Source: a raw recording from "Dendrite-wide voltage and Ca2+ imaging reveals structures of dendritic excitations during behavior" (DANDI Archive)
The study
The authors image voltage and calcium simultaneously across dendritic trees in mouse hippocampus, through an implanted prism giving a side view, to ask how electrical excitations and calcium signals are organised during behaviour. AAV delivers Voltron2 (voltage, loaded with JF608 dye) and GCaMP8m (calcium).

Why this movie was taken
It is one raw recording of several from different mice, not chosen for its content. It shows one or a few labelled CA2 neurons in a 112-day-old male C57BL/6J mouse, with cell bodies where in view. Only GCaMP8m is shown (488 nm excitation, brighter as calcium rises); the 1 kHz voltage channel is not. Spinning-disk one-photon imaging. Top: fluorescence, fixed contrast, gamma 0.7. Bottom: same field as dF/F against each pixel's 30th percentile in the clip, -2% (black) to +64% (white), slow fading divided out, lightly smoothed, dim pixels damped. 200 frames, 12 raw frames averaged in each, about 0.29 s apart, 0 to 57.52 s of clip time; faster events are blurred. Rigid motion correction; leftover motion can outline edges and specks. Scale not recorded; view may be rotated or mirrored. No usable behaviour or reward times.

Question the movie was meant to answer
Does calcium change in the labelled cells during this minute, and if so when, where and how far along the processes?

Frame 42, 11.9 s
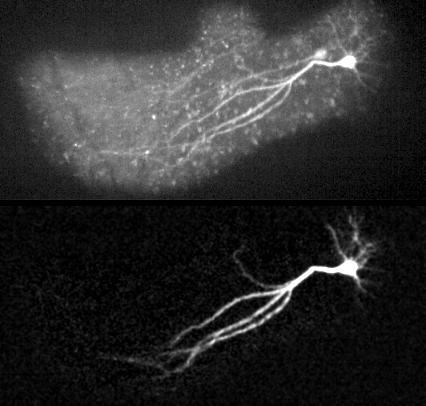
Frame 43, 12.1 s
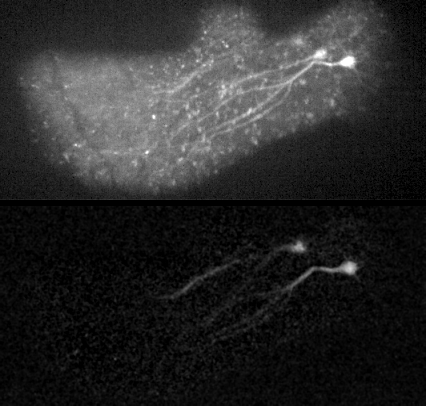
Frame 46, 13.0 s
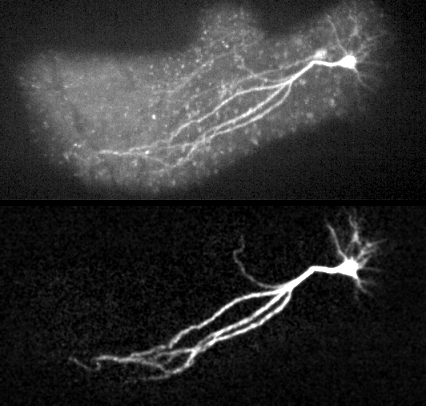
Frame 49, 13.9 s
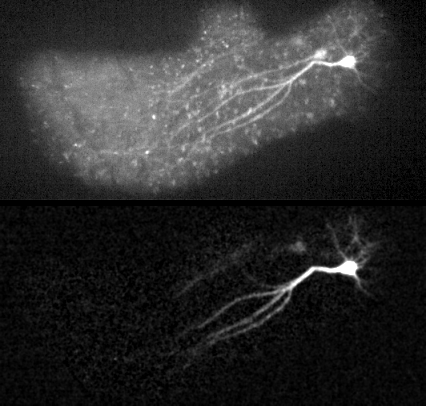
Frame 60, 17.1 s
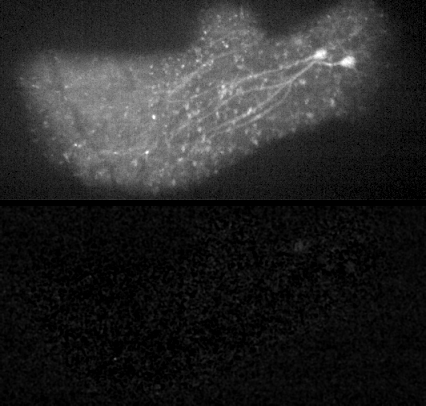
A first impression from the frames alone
Tuft calcium comes and goes between discharges that all look strong at the soma, and tuft-reaching events cluster in two short windows. Seen: the tuft lights at 11.9 s (faintly), 13.0, 30.9 and 31.5 s. It stays dark at 18.2 and 28.0-28.3 s although soma and trunk are very bright, and at 32.4 s calcium stops mid-field. The tuft events form two pairs about 18 s apart, each pair lasting about a second. Inference: distal entry may be gated for a second or so by coincident distal (entorhinal) input, reduced dendritic inhibition or raised dendritic excitability, not set by somatic firing alone. Four events are few, and soma saturation hides differences in spike number.

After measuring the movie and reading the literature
Bigger discharges carry calcium farther, with exceptions
In one mouse CA2 neuron, calcium clearly lit the far dendrite tips in 4 of 18 discharges, and these were the four largest, so discharge size explains most of the pattern, although one later discharge favoured one branch and faint tip calcium came just before the biggest one.

Needed but not possible first: spike counts and branch voltage. The 1 kHz channel is not in this clip, so firing, back-propagation and synaptic gating are untested, and every statement below concerns calcium in one cell over one minute.

The question is whether calcium entry into the far dendrites is decided by something other than discharge size. The first reader saw the tuft light in some discharges and stay dark in others with an equally bright soma. The on/off pattern is real: the tuft is clear in 4 of 18 discharges. The equal brightness is not, because the soma is clipped in most strong events. In an unclipped stretch of dendrite the four tuft events are the four largest discharges, for every reference tried. The two time clusters are those same four events, so they add little.

The simplest account is graded invasion: larger discharges carry calcium farther. It is known in cortical layer 5, where small events fade before the tuft, and distance-dependent coupling is reported in CA3. A second clip of this mouse follows it (13 peaks); the C014 movie does not, and three other movies gave too few events or were not measured.

Several measurements speak against size as the whole story. Prediction of a left-out discharge reaches only R2 0.72, and among the 14 smaller discharges size and tuft signal are not demonstrably related. Discharge 110 gives slightly more tuft signal than the larger 42. In frames 110-111 one branch outweighs its sister (upper/lower 0.83, 0.69), while ten other usable events never fall below 0.95; two very small events also read low. The reversal survives another template and pixel shifts, and the excess follows this cell's own processes. Lastly, faint tuft-shaped calcium, about 5 SD, appears in frames 44-45 with a weak trunk, just before the largest event. This is the best support for the first reader's idea of distal input, but it is one instance, found after searching, and could include slow decay after frame 42.

Averaging 12 raw frames mixes rise with decay and hides the order of events within 0.29 s. It could add to frames 44 and 111 but less easily to 110, a fresh rise. Motion is at most 0.05 px in the frames checked. Projection could hide an overlapping cell, as it did in C014 frame 78.

I conclude that size explains most of the tuft pattern here (about 65%), with branch- or history-dependent variation probably real but resting on single events. Branch-specific activity after global events is known in cortex. The source preprint was not readable. The decisive test is branch voltage at 12.4-13.3 s and 30.5-32.5 s.

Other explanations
1. Distal input or plateau helps start the largest events and enlarges the proximal signal too, so size is effect rather than cause. For: frames 44-45 before frame 46 (1 of 4 tuft events). Frame 107, before 108, has faint tuft signal (4.6 SD) but its trunk is active too. Against: no clear early signal before 42 or in frame 106. Order within 0.29 s is untestable. About 30%, overlapping the best explanation.
2. A second-long distal gate independent of firing (the first reader's). For: two doublets, C014 frames 72 v 182, frames 110-111. Against: no large proximal discharge lacks tuft signal; frame 109, between 108 and 110, is small and near dark. About 12% as main cause. Inhibition and entorhinal input untested.
3. Display saturation makes unequal somata look equal. Shown; explains the surprise, not the tuft signal.
4. Overlapping cell. Real in C014 frame 78. Unlikely for 110-111, where the residual follows this cell's soma, trunk, lower branch and tuft; not excluded for the faint signal in 44-45.
5. Averaging. Twelve raw frames per frame mix rise and decay, so branch-specific decay could add to frame 111 and slow tuft decay after 42 could add to 44; it less easily explains 110, a fresh rise. Measured shifts are <=0.05 px, so motion is not the cause. Leakage from frame 46 should show the brighter trunk too. Prism projection could hide overlap in depth. The one-minute excerpt limits event number.

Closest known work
All opened at passages only.
PMC6974354, nearest for the main pattern: V1 layer 5 in vivo; nearly all tuft events are seen at the soma, about 40% of somatic events attenuate with distance, small ones more. Differs in cell type and area.
PMC13475495, nearest in hippocampus: CA3 cells in navigating mice; coupling falls with distance, global large events as putative plateaus, and separate dendritically initiated spikes with large dendrite-to-soma attenuation. Differs in CA3 and two-photon.
PMC6821494, nearest for frames 110-111: branch-specific sustained calcium after global events in cortex. Differs: that is persistence, 110 is a fresh rise.
PMC13050696: review of branch-specific and stochastic back-propagation failure.
PMC4270080: CA2 distal sodium spikes let entorhinal input drive firing; slices.
Left as possibly new: seeing size-dependent reach, and one branch reversal, across a CA2 apical tree in a behaving mouse, subject to the unread source paper.

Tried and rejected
Soma as reference: clipped. Threshold-linear fit: worse than power law. In-sample R2 0.94 as the headline: withdrawn, leave-one-out is 0.72. Clustering as independent evidence of a gate: rejected, same four events as the largest. C014 frame 78: another cell. Frame 12 v 64 distal difference: weakened, frame 12 coincides with field-wide haze. My earlier statement that no small proximal signal has clear tuft signal: withdrawn because of frame 44. Accelerometer and CA1 branch-spike papers: searched, not found.

